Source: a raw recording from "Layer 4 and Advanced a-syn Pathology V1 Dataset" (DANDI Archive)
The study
Alpha-synuclein preformed fibrils, which seed Lewy-like aggregates, were injected into mouse primary visual cortex (V1), and neuronal calcium was imaged there in living mice: layer 4 at 3-6 months after injection, and another mouse line at an advanced stage.

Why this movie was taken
It is one of many runs collected to follow V1 activity; nobody chose it for what it shows. It is a spontaneous activity run in live Scnn1a-Cre:GCaMP8s mouse 1805, 4 months after injection; the file does not say whether fibrils or control were given. GCaMP8s, mainly in layer 4 excitatory neurons, brightens when they fire; it does not label aggregates. Left: two-photon fluorescence, fixed contrast. Right: same field, rise above each pixel's 30th percentile in this clip (dF/F), black 0% to white +93%; fine speckle is noise, embossed edges are tissue motion. Clip 0 to 59.6 s, 150 frames, each averaging 4 raw frames taken at 10 per second (about 0.4 s per frame), so faster events are blurred. It covers raw frames 319-918 of 3000. Frames were rigidly aligned (up to 5 px) and smoothed; bleaching was not corrected. Scale and depth are not recorded; the picture may be rotated or mirrored.

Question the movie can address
What spontaneous calcium activity, if any, occurs in this field, where and when, and is it separate or shared between cells?

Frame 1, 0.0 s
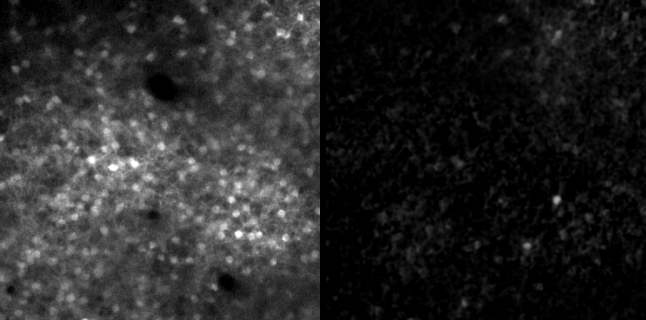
Layer 4 excitatory neurons of mouse V1, the small somata packed through this field, normally receive visual input from the thalamus, excite one another locally and pass activity to the upper layers. Each loads with calcium when it fires, and GCaMP8s reports that rise; the haze between somata is the neuropil, their dendrites and axons plus some out-of-focus signal. Unlabelled blood vessels probably make the round dark gaps. Resting brightness varies greatly between cells and is highest in a broad band across the middle of the field, but this could reflect expression, focus or tonic firing, so it is not a measure of activity. With no stimulus programmed, the run asks whether the network fires by itself, and whether cells do so alone or together. Alpha-synuclein seeding could alter that balance in other animals of the study, but this mouse's treatment is not given.

At the outset the population is mostly near its own baseline. One soma beside the bright band stands clearly above it, with a second, weaker one nearby, consistent with recent firing in individual cells. Neuropil in one patch toward a corner is about 15% above baseline, so weak shared activity is probable there; a fainter patch within the close-up is up only a few percent and could be noise.

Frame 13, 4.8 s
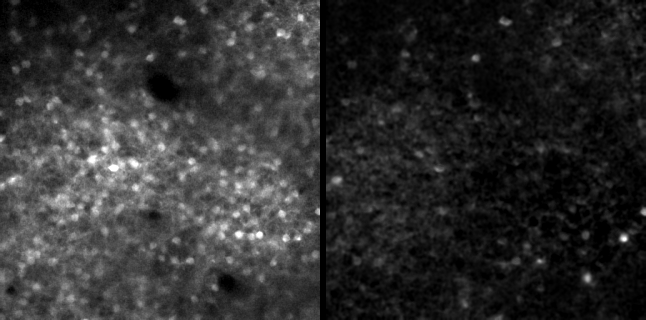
Individual layer 4 neurons are firing in turn, each on its own schedule, so the spontaneous activity so far is mostly sparse and staggered. The soma that stood out at the start fades within about 2 s, and its weaker neighbour declines more slowly. Meanwhile a neuron at the field's edge, far from both, switches on by 1.6 s and stays elevated. From about 3 s two more brighten, one at the end of a row of bright somata and one near the lower vessel gap, and a cell beside the largest gap peaks near 4 s. Staying up for a second or more suggests repeated spikes, since GCaMP8s would probably decay faster after a single one.

From 4.0 s a weak, diffuse rise also spreads through the neuropil on one side of the field, with less on the other. This could be shared local input, but crescent-shaped soma edges point to some tissue movement, so synchrony of single cells is unproven. The neuropil patch toward the corner fades by 1.2 s and returns from 2.8 s, so that region is active in separate bouts.

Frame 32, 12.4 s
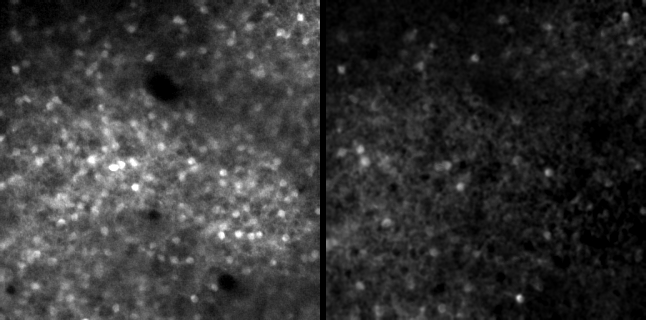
Layer 4 activity is mostly sparse, but at 5.2 s four central-band neurons stacked close together brighten within one 0.4 s frame, two of them strongly. This is the clearest co-activation so far. Neuropil around them is up about 15% and near its floor across the opposite side, so shared local input or mutual excitation is likely. They leave it separately: the lowest neuron dims almost at once and the upper one over about a second, while a resting-bright oval neuron among them fires again near 7.6 s and from 9.6 to 10.0 s.

The neuron at the end of the bright row stays high until about 8.4 s and fades by 9.6 s, probably sustained by repeated spikes. Another neuron, near one side, switches on at 8.0 s and peaks at 8.8 s amid a regional neuropil rise of about 20%; the haze falls by half while the soma is still fading at 10.0 s.

By 12.0 s several scattered neurons, including an adjacent pair, are moderately elevated. Neuropil is up everywhere, about 20% on the side opposite that flash and about 10% on parts of the other, yet most somata do not stand out from it. A widespread drive would fit, reaching far but recruiting few neurons strongly.

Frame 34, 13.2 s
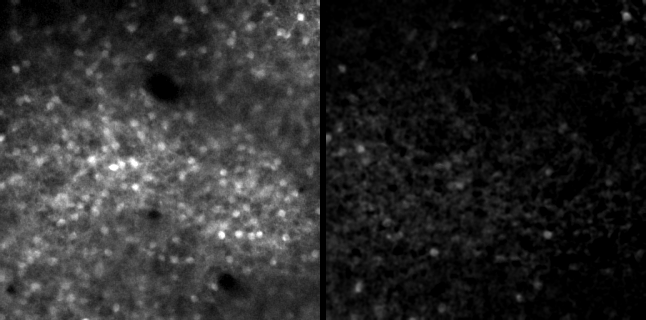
The moderate shared rise is ending, and the neurons that took part leave it at different speeds. One strong participant, a different cell near the lower vessel gap from the one seen at about 3 s, loses roughly a third of its signal by 12.8 s and most of it by 13.2 s. In the adjacent pair, one neuron dims first while its neighbour holds until 12.8 s and is still weakly elevated at 13.2 s. These staggered declines suggest that each cell fired its own number of spikes, even if a common input helped start them.

The neuropil haze spreads somewhat wider at 12.8 s, then halves across the field by 13.2 s. Waning input would fit, but a slight focal shift could contribute, because fine embossed edges appear on one side.

Against that dimmer background, a neuron at one end of the bright row becomes clearer, a small soma below the central band persists, and a resting-bright neuron in a far corner stays elevated. Spontaneous firing therefore continues in scattered individual cells.

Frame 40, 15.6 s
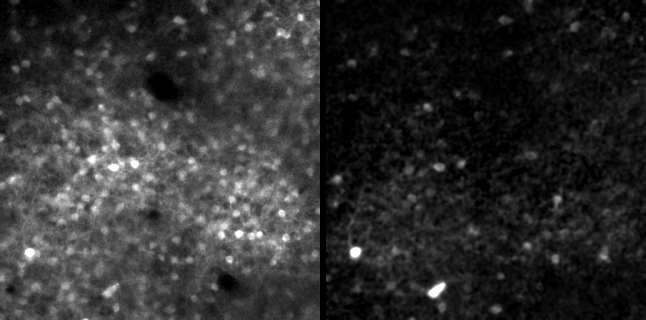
Two layer 4 neurons fire far more strongly than anything seen so far, after a lull at 13.6 s in which the whole field falls close to baseline. Both switch on by 14.4 s. A round neuron keeps brightening through 15.6 s, so calcium probably accumulates from repeated spikes. An elongated cell nearby exceeds the dF/F ceiling by 14.8 s but stays only moderately bright in raw fluorescence, because its baseline was low; it is probably a soma and proximal dendrite cut obliquely.

As the round neuron intensifies, a thin curved process running from it lights up, clearest from 15.2 s. This is probably a dendrite loaded with calcium by back-propagating spikes, although an axon is possible.

A few other neurons, one in the central band and some across the field, rise weakly from 14.4 s amid faint neuropil haze, and another in the central band joins at 15.6 s. Shared input may have helped the two begin together, but one near-coincident onset cannot show coupling, and most neurons stay quiet.

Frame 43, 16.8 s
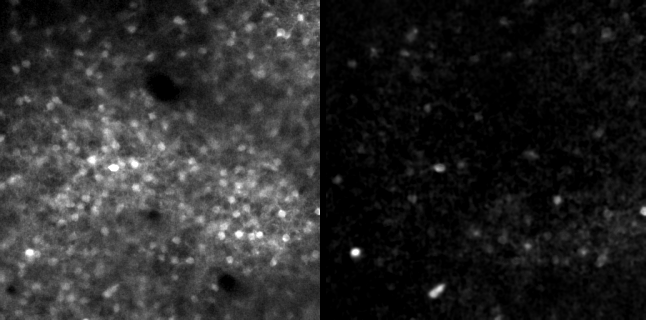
The two strongly active neurons now part ways: calcium clearance has overtaken firing in the elongated cell, while the round one stays close to its peak. The elongated cell declines from 16.0 s, drops below the dF/F ceiling by 16.8 s and has by then lost nearly half of its rise. The round neuron remains near the ceiling, so continued firing or the start of a decline cannot be separated there. Its thin process is lost by 16.0 s. Thin processes generally clear calcium faster than somata because of their high surface-to-volume ratio, but this one was weak, and streaked texture at 16.0 s suggests a shift that could have hidden it; its continued absence in the steadier later frames favours a real decline.

Others separate too: one central-band neuron stays elevated while its neighbour fades, and the soma that stood out at the start of the run peaks again at 16.0 s. The neuron cut by the field's far edge, active from about 1.6 to 9 s, returns at 16.4 s and is strong by 16.8 s, with faint neuropil haze on that same side. Local input may contribute, but most neurons there stay quiet, so a previously active cell has fired again without wide recruitment.

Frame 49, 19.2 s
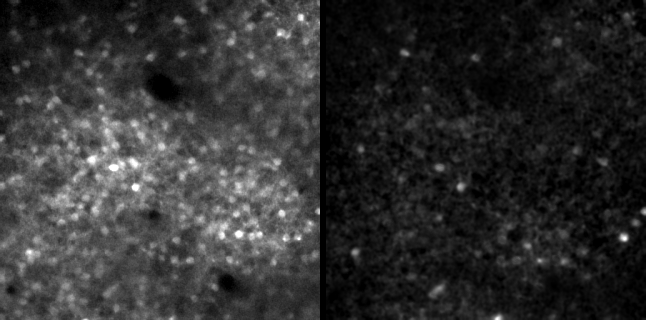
The oval resting-bright neuron in the central band, which fired several bouts between 5 and 10 s and was already weakly elevated, fires a strong new one, reaching the dF/F ceiling by 17.2 s and then fading gradually through 19.2 s. At its peak, thin processes radiate from the soma, probably dendrites invaded by back-propagating spikes. They are lost within 0.4 s, much sooner than the soma signal. Local neuropil and a few neighbouring somata brighten weakly in that same frame, and two of these somata linger to 17.6 s. This fits brief shared input with very unequal responses, though the neuron's own processes may contribute to the haze.

The elongated neuron keeps fading, and the round one, near its ceiling until about 17.6 s, finally declines, so its bout lasted longer. Meanwhile, beside the far-edge neuron, the cell at the end of the bright row climbs again from 18.0 s to a strong signal at 18.8 s, and a soma cut by a different edge joins. At 19.2 s another central-band neuron switches on within one frame. Neuropil rises with it by about 10% throughout the field, which suggests a widespread weak input rather than a purely local one.

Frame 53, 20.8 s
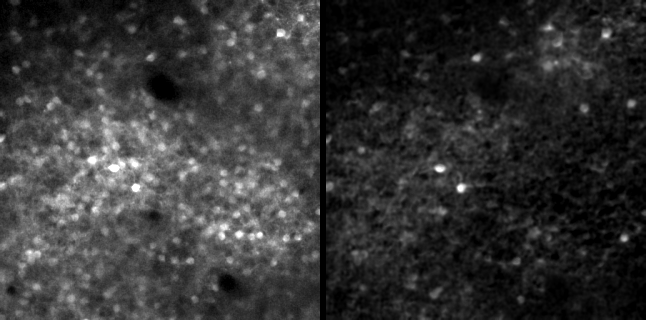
Two resting-bright neurons close together in the central band fire strong bouts in sequence. The oval one, which last burst at 17.2 s, builds from 20.0 s and is very bright by 20.4 s, while the rounder one dims at 19.6 s, then surges by 20.8 s with a thin curved process extending from its soma, probably a dendrite carrying back-propagated spikes. Their offset onsets argue against strict synchrony, although staggered responses to shared input remain possible. A cell touching the oval neuron rises only briefly, near 19.6 s.

Elsewhere, a neuron near the largest gap is strong by 19.6 s and stays up, and two distant neurons switch on together at 20.0 s. By 20.8 s a small patch of somata and neuropil near one corner is up by about a third, a clear local grouping consistent with shared input. Broader haze, strongest around the central band, also grows. Embossed texture marks motion from 20.4 s, but a sideways shift cannot raise the average brightness of whole regions, so much of this haze is probably neuropil activity. The earlier round and elongated pair, and the strong neuron beyond the bright row, keep fading.

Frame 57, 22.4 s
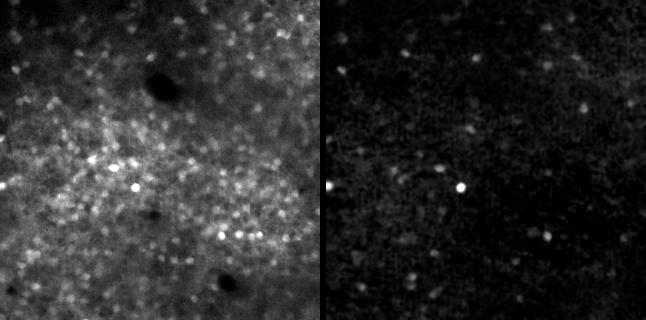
A widespread neuropil rise crosses the layer 4 field while one neuron fires its strongest bout. Neuropil grows to its highest level so far at 21.6 s, up 10-30% in every part of the field, and many somata rise weakly with it. It halves by 22.0 s. Somata remain sharp and gain contrast during the rise, so lost focus does not explain it; a brief shared input does. In other V1 recordings, from layer 2/3, neuropil also fluctuates coherently over at least 200 µm (PMC5519560).

The round central-band neuron stays above the dF/F ceiling from 21.2 s through 22.4 s. Several thin processes radiate from it at 21.2 and 21.6 s, and the curved one remains lit until 22.0 s, longer than the process signals in earlier bouts. Continued back-propagating spikes would explain this, with the loss by 22.4 s suggesting that firing is slowing while somatic calcium lags. A straight lateral streak is less certain, since a neuron cut by the opposite edge shows a similar one. The oval neuron fades throughout.

That edge-cut neuron switches on by 21.2 s and stays strong. The corner group narrows to two somata, which then fade. At 22.4 s, the neuron at one end of the bright row and two distant neurons stand out as the background quiets.

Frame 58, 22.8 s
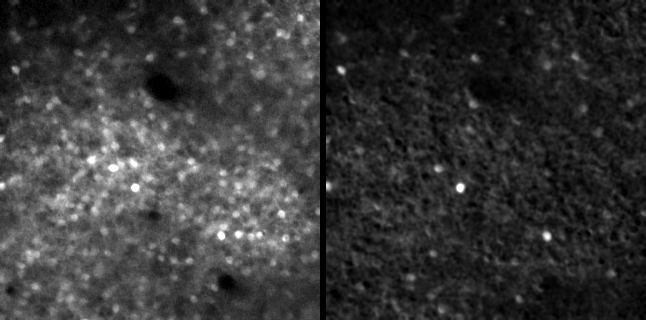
Layer 4 firing keeps passing between individual cells. The neuron at one end of the bright row, only moderately elevated at 22.4 s, climbs close to the dF/F ceiling within one frame, so it probably fired further spikes. The other bright neurons in its row do not follow with a comparable rise, which argues against the row acting as a unit. Far away, near another edge of the field, a second neuron also strengthens. Two such cells rising in the same frame is too little to show a drive they share with each other.

The round central-band neuron stays above the ceiling with no visible process, still consistent with slow somatic clearance, though continued firing cannot be excluded at saturation. The oval neuron remains weakly elevated, while the edge-cut neuron weakens; its calcium may be falling, but a small shift could also move it partly out of view.

Background brightness jumps in the same frame by a similar amount, 14-20%, in every part of the field. Its embossed texture shows that tissue moved, but a sideways shift would not brighten whole regions. A second, more uniform neuropil event is therefore likely, with a small focal change possible.

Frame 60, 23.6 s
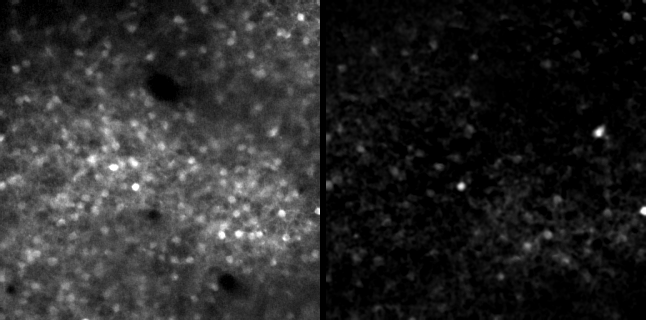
Firing passes to two other layer 4 neurons on the same side of the field as the bright row, while the previous bouts end. A neuron with a low resting signal, well away from the row, switches on within one frame at 23.2 s and stays strong at 23.6 s; its pointed outline suggests that the base of a dendrite is also loaded. The neuron cut by the far edge, last strong at about 17-19 s, returns only at 23.6 s, although a small lateral shift could help bring it into view. Their offset onsets make this look like another handover rather than one synchronous event.

The bright-row neuron and the distant one that strengthened with it both fall sharply by 23.2 s, so their last bursts were short. The round central-band neuron declines more slowly, consistent with clearance after its longer bout.

The widespread background rise is still about 13% above baseline at 23.2 s and 5% by 23.6 s. That decay over two frames is what a brief neuropil event would give, although focal recovery is not excluded. Weak haze and a few dim somata remain around the bright row, perhaps local shared input.

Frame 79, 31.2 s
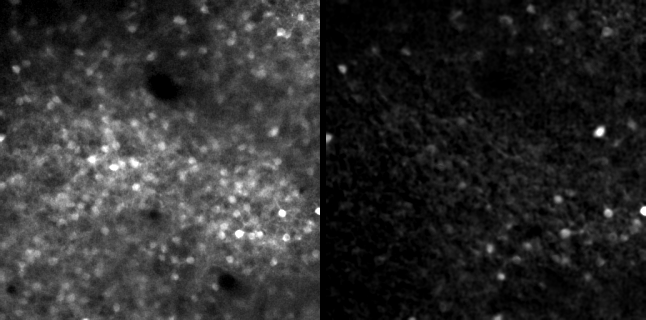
Layer 4 activity falls into a lull, then returns as a loose group of neurons on the bright-row side. The round central-band neuron fades to near baseline by 26.0 s, as expected of clearance after its long bout, while the low-baseline pointed neuron declines until 27.2 s. By then a neuron above the row is firing, with faint processes on opposite sides, probably dendrites.

By 28.8 s the pointed neuron is strong again, a row neuron and another nearby are bright, and the latter sends out a straight, probably dendritic, process. It dims by 30.0 s and partly recovers by 31.2 s, suggesting renewed firing, while the row neuron fades. The edge-cut neuron, nearly silent at 27.2 s, saturates by 30.0 s. Such clustering suggests shared local input, but levels diverge and row neighbours do not rise comparably. Streaks at 28.8 s indicate motion; the weak, broad haze afterward could be neuropil input or a focal shift.

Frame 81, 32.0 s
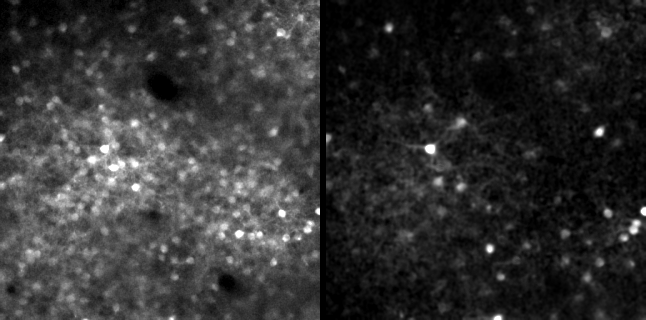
A local group of layer 4 neurons in the central band switches on almost together, a near-synchronous recruitment resembling the one at 5.2 s: the upper neuron of that earlier stack leads again. It fires far harder than the rest, bright by 31.6 s and above the dF/F ceiling at 32.0 s, with a lateral process that lengthens and a shorter one below, probably dendrites filling with calcium from back-propagating spikes. Two somata below it, one above and an elongated cell to one side rise moderately in the same frame, and the elongated cell strengthens further. Neuropil around them brightens by 32.0 s. Shared input or local excitation could explain this, but 0.4 s frames cannot separate them. The embossed motion texture of 31.2 s has cleared, so refocusing may add to the first step but less to the continued growth.

Elsewhere, small somata beside the saturated edge neuron strengthen, and a distant neuron switches on by 31.6 s. One below the bright row flashes at 31.6 s and has lost nearly half its signal at 32.0 s. Timing and strength therefore still differ between cells, and many remain quiet.

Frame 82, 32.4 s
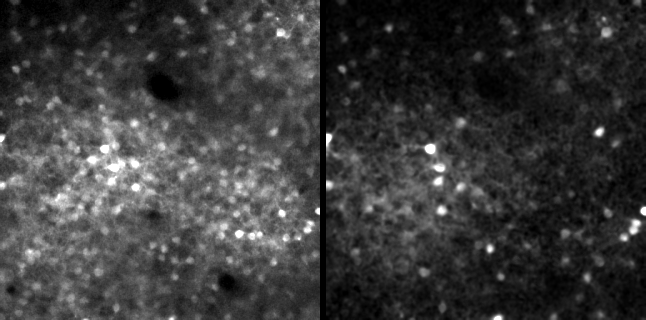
The central-band group recruits more layer 4 neurons, extending the near-synchronous event with staggered onsets. Just below the still-saturated first neuron, the resting-bright oval neuron goes from a faint outline to very bright within one frame; that outline may account for part of the "shorter process" I described at 32.0 s. The soma beneath it strengthens, and a nearly quiet one lower down switches on. The same four, in this vertical stack, brightened together at 5.2 s, which suggests that they share inputs or excite one another. Two neurons cut by the adjacent field edge also rise, although a small lateral shift could contribute there.

Neuropil is now up about 30% around the group and at least 10% in every other part of the field, roughly half as much on the opposite side. Cell-sized dark spots within it are probably somata that have not joined; resting-bright somata as a set brighten with the haze, so focus has not been lost. A widespread input with a strong local peak fits better than purely local or uniform drive.

Participation is still uneven: the elongated cell dims slightly, the soma above the group is lost, and the first neuron's lateral process becomes fainter and patchier. A far-off neuron fades, while the saturated edge neuron's cluster beyond the bright row persists.

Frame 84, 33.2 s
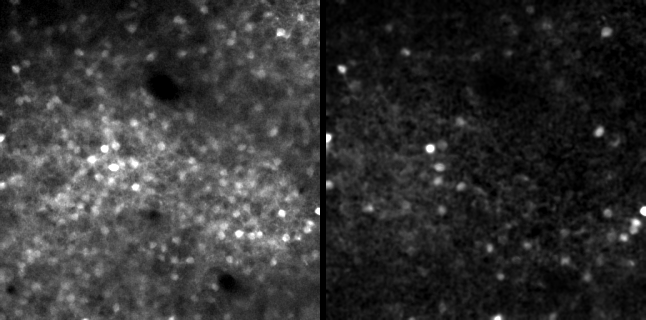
The central-band event is winding down within a second of its peak, and its neurons leave it at different rates. The lowest recruit loses over a third of its rise by 32.8 s and half by 33.2 s, while the oval neuron and the soma beneath it fade in steps to moderate levels by 33.2 s. The first neuron stays above the dF/F ceiling, so its clearance or continued firing cannot be read, but its lateral process is gone by 32.8 s, so strong dendritic loading has probably ended.

Neuropil haze around the group falls stepwise, from about 30% to 20% by 32.8 s and a little lower at 33.2 s, in step with the lowest recruit and somewhat ahead of the others. This fits a brief shared input or local excitation followed by clearance at cell-specific rates; the haze does not vanish before the somata.

Other neurons follow their own course. One to one side of the group, already rising at 32.4 s, peaks at 32.8 s and then eases, and a distant neuron near the field edge strengthens through 33.2 s. A dim soma appears beside the first neuron only at 33.2 s, while the saturated edge neuron's cluster persists.

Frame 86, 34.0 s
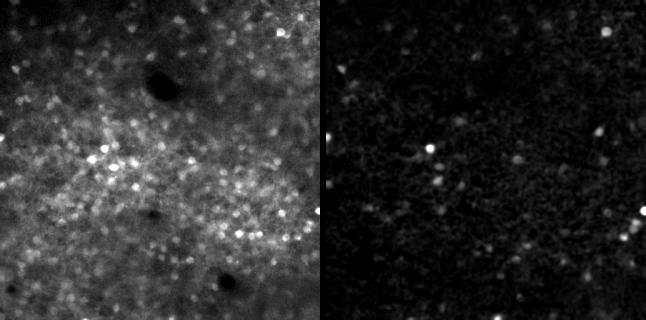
The central-band neurons are mostly clearing calcium now, and their shared event gives way to a quieter background with uneven aftermath. Neuropil haze falls again by 33.6 s and stays low, so little regional drive seems to remain. The oval neuron, the one to the side of the group and the dim soma beside the first neuron all fade, the last nearly to background. The first neuron stays above the dF/F ceiling, so its clearance or continued firing still cannot be read.

The soma beneath the oval neuron instead dims at 33.6 s and brightens at 34.0 s, as does a resting-bright neuron in a far corner. Renewed spikes could explain both, but fine embossed texture at 34.0 s indicates a shift that may contribute. It also makes a faint smear beside the first neuron unreliable as a returning process.

A neuron farther along the band rises at 34.0 s, perhaps the next handover. The saturated edge neuron and its close neighbours remain elevated, outlasting the central event.

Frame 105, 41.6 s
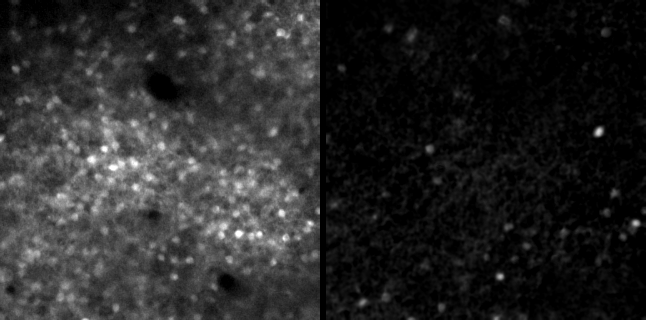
Layer 4 firing moves from the central band to the bright-row side, then subsides. Before it does, the soma beneath the oval neuron fires a second strong bout at 34.4 s, nearly as bright as at 32.4 s, and neuropil rises briefly across the field at 34.8 s, so the central event has an echo. The first central neuron drops below the dF/F ceiling from 35.6 s and is nearly at baseline by 39.2 s, so its calcium is finally clearing; a weak signal at 41.6 s may be modest new firing.

By 37.6 s several neurons around the row are elevated while the opposite side is dark, suggesting shared local input, although a focal shift could deepen that contrast. The low-baseline pointed neuron that fired from 23.2 s, nearly silent at 36.4 s, is near the ceiling again by 37.2 s and remains strong through 41.6 s, probably through repeated spikes.

The edge neuron fades from saturation by 37.6 s, while its close neighbours diverge: one nears the ceiling at 39.2 and 40.4 s as another drops out. A neuron toward the lower vessel gap peaks at 40.0 s. Regional haze around and beyond the row appears at 38.8 s. A broader haze at 41.2 s comes as somata lose sharpness, so focus probably contributes to it. Regional recruitment thus still produces individual firing patterns.

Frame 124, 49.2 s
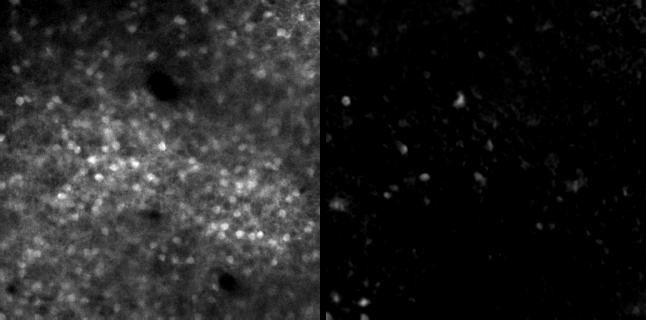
Layer 4 firing moves from the bright-row side to the opposite side of the field, where a loose group of neurons becomes active, but the tissue has also moved. The pointed neuron winds down from 42.8 s and is lost by 46.8 s, so its long bout is over. Somata blur between about 42.8 and 44.0 s while haze spreads, so defocus explains much of that haze. The fine structure afterward differs slightly and lastingly from the first 40 s, which indicates a small shift of the imaged plane. Some neurons appearing now may therefore have come into view. From 45.6 s the background is dark, close to the level of the lull near 26 s, so weak neuropil activity is also plausible.

A soma near a field corner, hardly visible earlier, is bright from about 45.6 s, and a resting-bright neuron in the central band strengthens by 46.8 s. At 48.0 s several nearby somata and a diffuse patch at the field edge join, and neuropil on that side rises by several percent. The haze fades by 49.2 s, while two band neurons have flashed, the first one dims, and a neuron beside the largest gap becomes prominent. This fits brief regional input followed by cell-specific firing, with most neurons still quiet.

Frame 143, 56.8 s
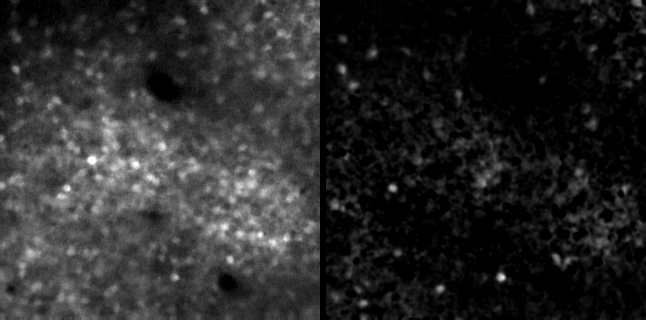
Layer 4 firing passes back toward the bright-row side as the previous group winds down, before repeated losses of focus make changes hard to read. The neuron beside the largest gap and the one near the field's side edge strengthen until about 51 s, then fade with partial rebounds. In the central band, one of two neighbouring somata outgrows its partner at 52.4 s and stays strong at 54.4 s, so their firing is not locked. A neuron below the row strengthens from 50.4 to 54.4 s, probably through repeated spikes. Another above the row, the soma that stood out at the start of the run, is modestly elevated from 51.6 s and surges at 54.8 s, reaching the dF/F ceiling by 55.2 s.

Focus begins to slip at 54.8 s and is worst at 55.6 s, when somata blur across the field and resting-bright cells turn into dark spots within haze. It partly recovers by 56.4 s, then slips again at 56.8 s. The haze is therefore not good evidence of shared input. In that last frame the neurons above and below the row both collapse while a small soma near the lower vessel gap jumps up. Such opposite one-frame steps could come from the shifting plane as well as from firing.

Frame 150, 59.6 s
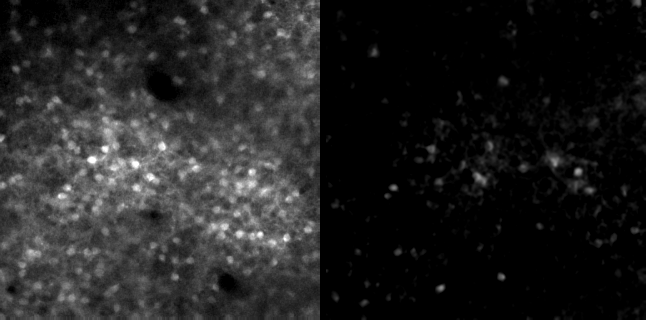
Layer 4 activity ends with a compact group of neurons firing together in the band above the bright row. The defocus haze persists at 57.2 s, then clears as somata sharpen by 58.4 s. The group emerges at 58.0 s and is clear at 58.4 s, with several adjacent somata and the neuropil between them elevated while most of the field is dark, so shared local input or mutual excitation is likely. It fades through 59.2 s, then partly returns at 59.6 s: one soma becomes its brightest member, and another has faint radiating processes, probably dendrites. Central-band somata rise too. The field-wide dimming at 59.2 s may exaggerate this rebound, but the unequal gains suggest renewed firing.

Elsewhere, the small soma near the lower vessel gap mostly declines and a distant neuron peaks near 57.6 s. A soma beside the largest gap steps up only as focus returns, at 58.4 s, so it may simply have come into view.

Over this clip, strong spontaneous firing is mostly staggered between individual cells, with local co-activation at 5.2, 31.6-32.4 and 58.4 s. Weaker neuropil rises near 21.6 and 32.4 s reached every part of the field but recruited only a minority of neurons. Without the treatment or a control, none of this can be attributed to alpha-synuclein.

